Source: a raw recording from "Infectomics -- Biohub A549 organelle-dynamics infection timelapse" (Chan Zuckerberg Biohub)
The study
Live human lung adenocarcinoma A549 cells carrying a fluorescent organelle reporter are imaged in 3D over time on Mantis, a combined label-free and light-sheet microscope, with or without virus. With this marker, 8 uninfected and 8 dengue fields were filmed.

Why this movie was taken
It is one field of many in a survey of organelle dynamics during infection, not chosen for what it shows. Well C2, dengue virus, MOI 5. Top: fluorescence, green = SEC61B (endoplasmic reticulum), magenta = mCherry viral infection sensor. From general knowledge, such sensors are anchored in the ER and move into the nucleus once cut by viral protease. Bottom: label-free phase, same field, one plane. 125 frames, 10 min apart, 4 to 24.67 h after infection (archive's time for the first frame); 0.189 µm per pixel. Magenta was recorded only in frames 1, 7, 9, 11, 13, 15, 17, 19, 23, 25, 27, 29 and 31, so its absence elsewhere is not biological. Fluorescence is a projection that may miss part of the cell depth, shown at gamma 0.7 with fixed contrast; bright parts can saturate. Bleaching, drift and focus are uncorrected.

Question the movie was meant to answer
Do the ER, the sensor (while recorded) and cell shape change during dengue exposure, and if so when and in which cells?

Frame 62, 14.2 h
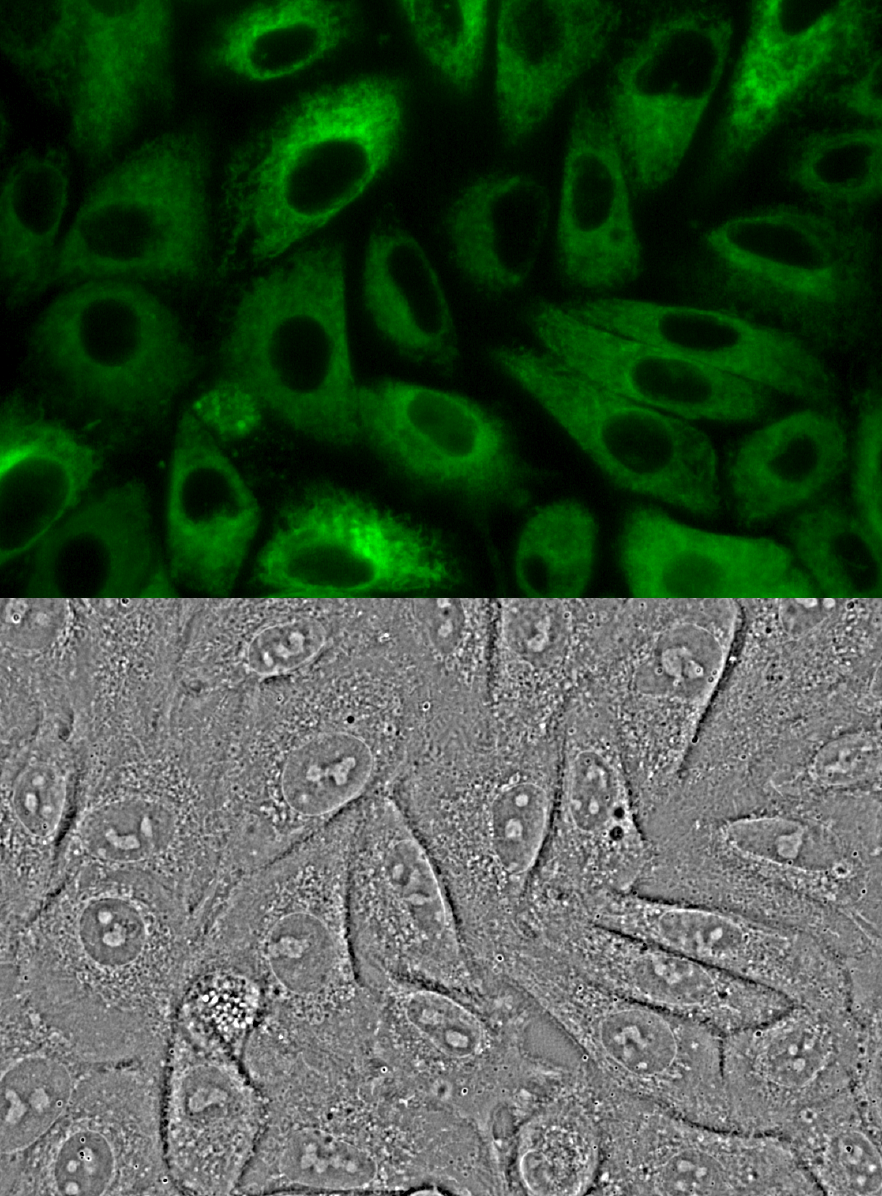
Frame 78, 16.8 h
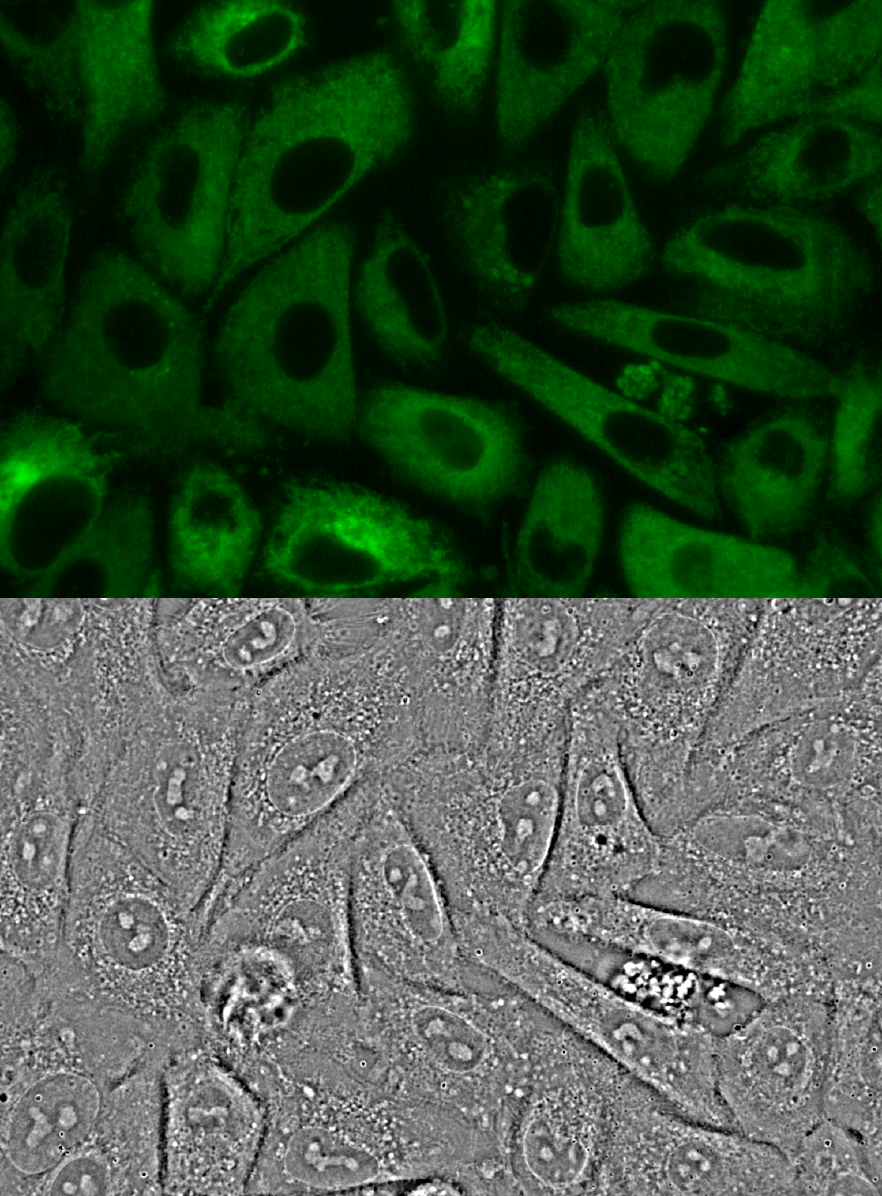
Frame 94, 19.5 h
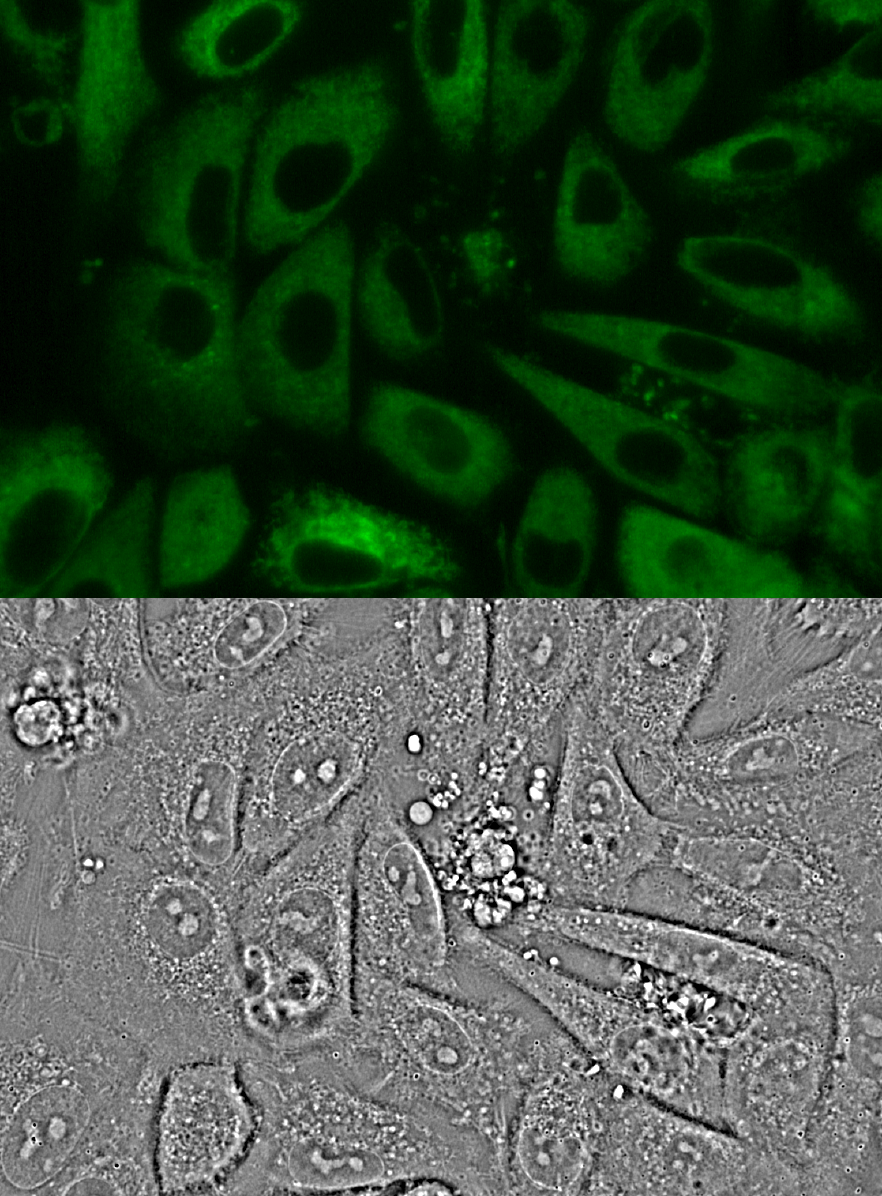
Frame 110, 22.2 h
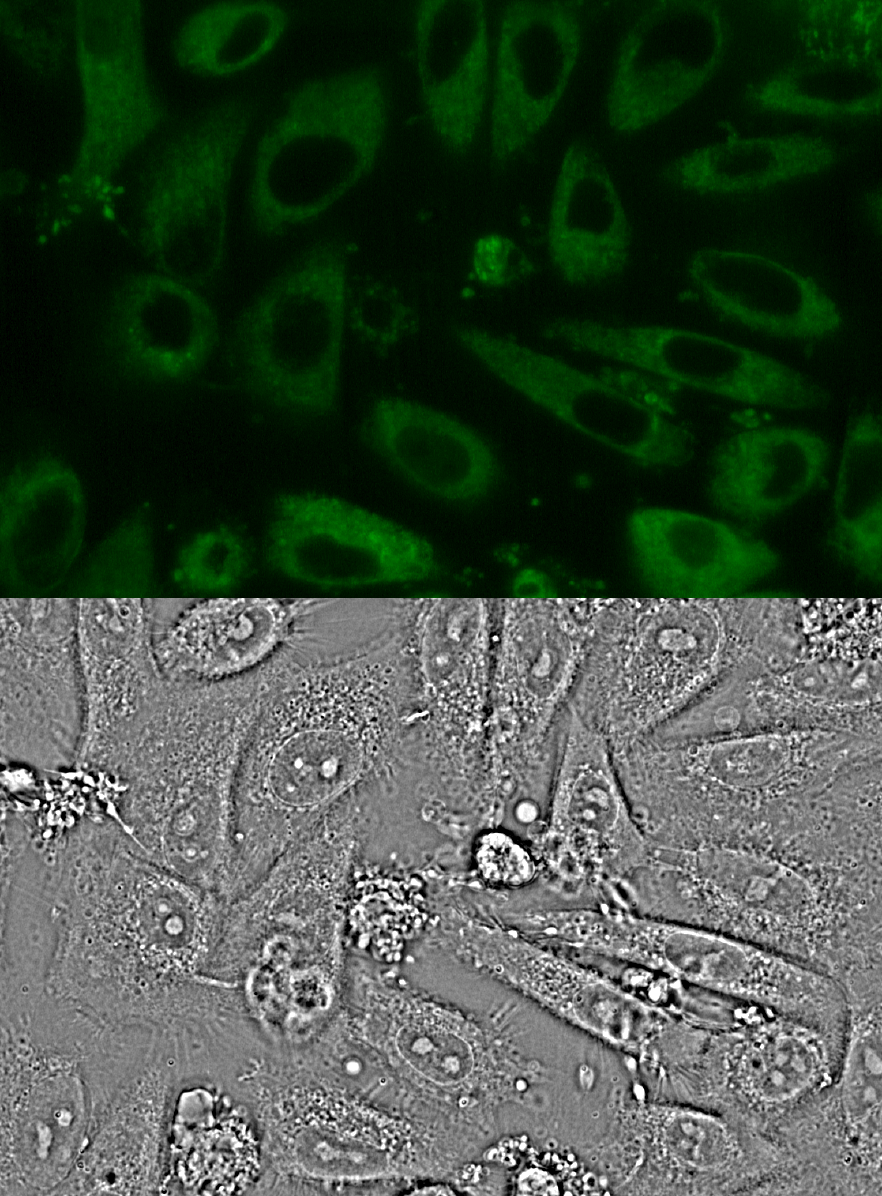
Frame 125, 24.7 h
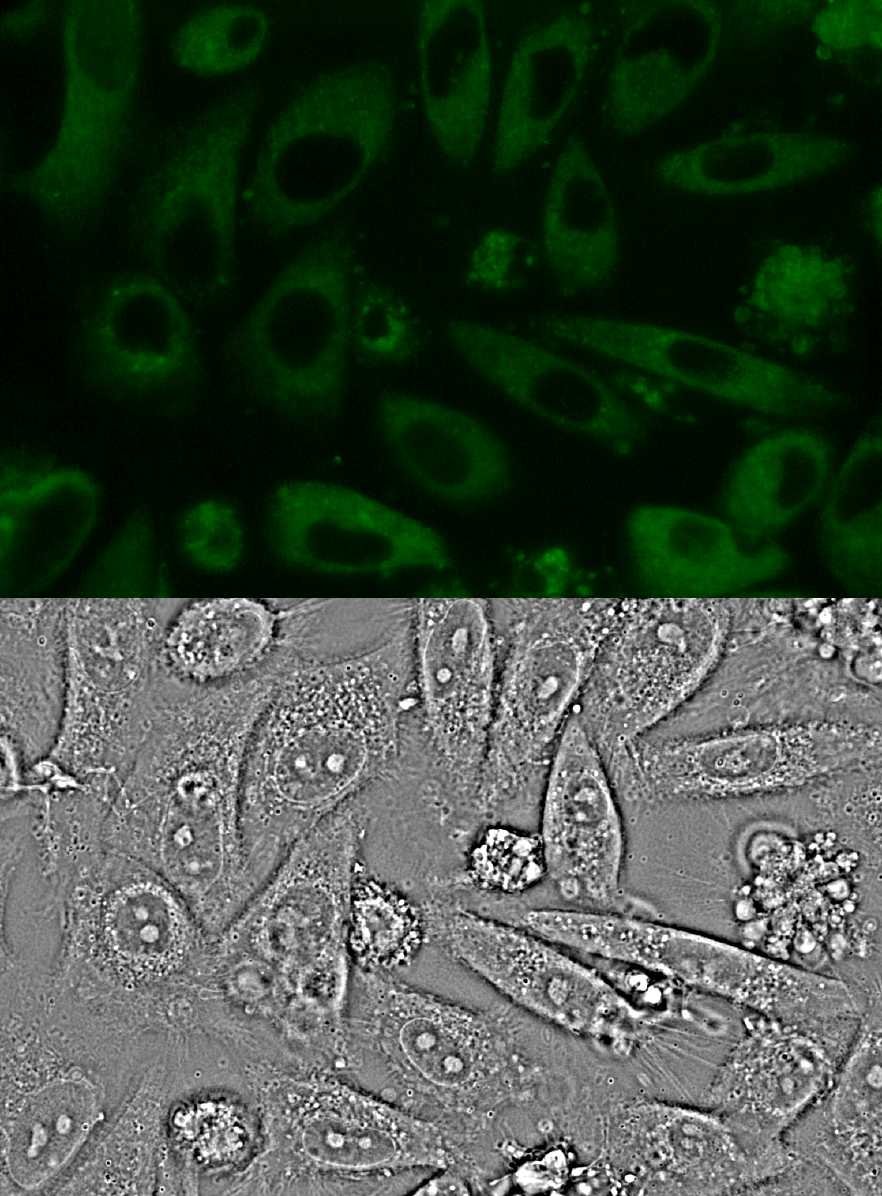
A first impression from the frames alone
A late-responding cell gathers its ER into a bright perinuclear ring while its nucleus stays intact. Seen: from about 19.3 h bright SEC61B spots appear at the nuclear edge. By 22.2-24.7 h the remaining signal is a tight ring around the nucleus with a dim periphery. Phase still shows a round nucleus with nucleoli in a granular cell. My notes say no clear dengue-type ER remodelling occurred, and this cell is the best exception. Known: flaviviruses gather ER membrane into perinuclear replication sites. Inference: this could be late replication-site assembly in a cell infected later, ER stress, or ER packing as the cell contracts before death.

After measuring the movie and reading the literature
One dengue-exposed cell's ER becomes spotted and lopsided
In one dengue-exposed lung cell, bright spots of the endoplasmic reticulum appeared around the nucleus about 16-17 hours after infection and the network then concentrated on one side of it, but one cell cannot show that the virus was the cause.

One cell, on the left of this dengue field, does change its ER. SEC61B is smooth early on; spots appear near the nuclear edge at about 16-17 h, three hours before the first reader dated them (score 0.22 at frames 66-70, 0.57 at the end; neighbour at most 0.28). At about 20-23 h the perinuclear/peripheral ratio climbs from 1.9 to 3.1 (neighbour 1.8 at the end), lopsidedly rather than as an even ring. Nucleoli and outline persist, but the nuclear area falls about 30% from its late peak, or 10-20% from earlier values.

'Late-responding' does not hold. The sensor in this nucleus was dim but rose 2.9-fold between 5 and 9 h; the field's median was 2.45-fold, uninfected medians 0.83-0.93, and 1 of 40 uninfected cells rose as much. Infection is inferred from the sensor.

The change is not shown to be infection-specific. Spots plus concentration occurred in 1 of 21 tracked dengue cells and 0 of 27 uninfected; spots alone in 2 of 21 and 0 of 27, and the second adjoins the target and may be contaminated. One further cell in another dengue well gained spots by eye. Against: fields as a whole show no concentration, and single-frame spot scores do not separate infected from uninfected fields. Uninfected cells came from one well, tracking loses dying cells, and cells of one well are not independent.

Could the projection cause it? In part. A projection that may miss some cell depth brightens thicker regions, so contraction or rounding could produce much of the radial ratio without ER moving. Discrete spots are harder to make this way, but vertical stacking cannot be excluded without 3D stacks. Fixed contrast and gamma were undone before taking ratios, though grey levels are coarse late on; a same-frame neighbour argues against focus or bleaching.

The cause is untested. I favour late infection-associated ER reorganisation with contraction (about 45%), over replication-compartment assembly (25%), geometry alone (15%) and lysosomal or autophagic material (12%). One other spotted cell collapsed at about 18 h, but another dying cell was hardly spotted until shortly before death, and the target survives to the end. The phase-granule correlation predates the spots, so it favours nothing.

No paper accompanies the record. ER clusters converging beside the nucleus from about 16 h are known for Zika, with dengue reported to be similar (PMC10754076), and perinuclear ER gain with a cleaved sensor is known for living dengue-infected cells (PMC9640912). What remains is one cell's timing.

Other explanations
1. Viral replication-compartment assembly (about 25%). For: scattered spots then a one-sided perinuclear mass, from about 16 h, as in PMC10754076. Against: 1 of 21 cells, although the sensor becomes nuclear in most cells of the other C2 field; no viral stain; resolution too low. May coexist with the best explanation.
2. Geometry: cell or nuclear contraction thickens the ER beside the nucleus in the projection (about 15%). For: periphery and nuclear area fall together. Against: spots began about 3-4 h before nuclear area fell.
3. SEC61B in lysosomes or autophagic bodies, or autofluorescent granules (about 12%). For: sensor puncta filled the same zone at 9 h; green texture correlates with phase granules (0.26-0.42 in frames 101-121). Against: that correlation was already 0.37 at frame 70, before the spots, so it is not specific; green/red puncta correlation is weak in this cell at 5-9 h (0.14-0.28) and slightly negative in late cells of C_2_000000. Untestable late in this cell because magenta was off.
4. Debris, bleaching, focus or saturation (under 5%). Against: the neighbour is a same-frame control; debris seen in phase lies on the neighbour, not the target.
5. Infection of this cell later than others: disfavoured by its sensor rise from 5 h.

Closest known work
Nearest: PMC10754076 (opened, passages read). Live super-resolution of ZIKV-infected cells: ER clusters form at several sites, merge and converge into perinuclear main replication compartments from about 16 hpi; DENV said to replicate in them too. Same: spots, then perinuclear concentration. Differs: viral proteins/dsRNA shown, >80% of ZIKV-infected cells at 32 hpi, other ER marker, HeLa in the time-lapse.
PMC9640912 (opened, passages read): live DENV sensor with luminal ER marker in U2OS; nuclear signal from about 8 h, perinuclear ER intensity rises with it. Differs: no spotted cell with a shrinking nucleus in the passages read.
PMC13288479 (opened, passages read): WNV and ZIKV in A549; ER and replication vesicles cluster on one side of the nucleus by 24 hpi. Differs: virus, fixed cells.
PMC11915877 and PMC7708840 (not opened): JEV NS1 concentrates perinuclear ER; ZIKV forms dense central tubular matrices.
Left as new: only the timing in one A549 cell with SEC61B, spots about 3-4 h before radial concentration.

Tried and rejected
The snapshot census did not separate infected from uninfected fields: thin or compact uninfected cells also score above 0.4. Only change within tracked cells was therefore kept, a choice made after seeing the snapshots. Tracking from frame 62 recovers the target (0.20 to 0.58) but loses dying and crowded cells, including the B2 cell spotted by eye, and leaves only 3 cells there. Late colocalisation with the sensor in the target was impossible. A bright juxtanuclear ER cell in C_2_000000 was already compact early and is not a repeat. Field overlap between the C2 movies was inconclusive.

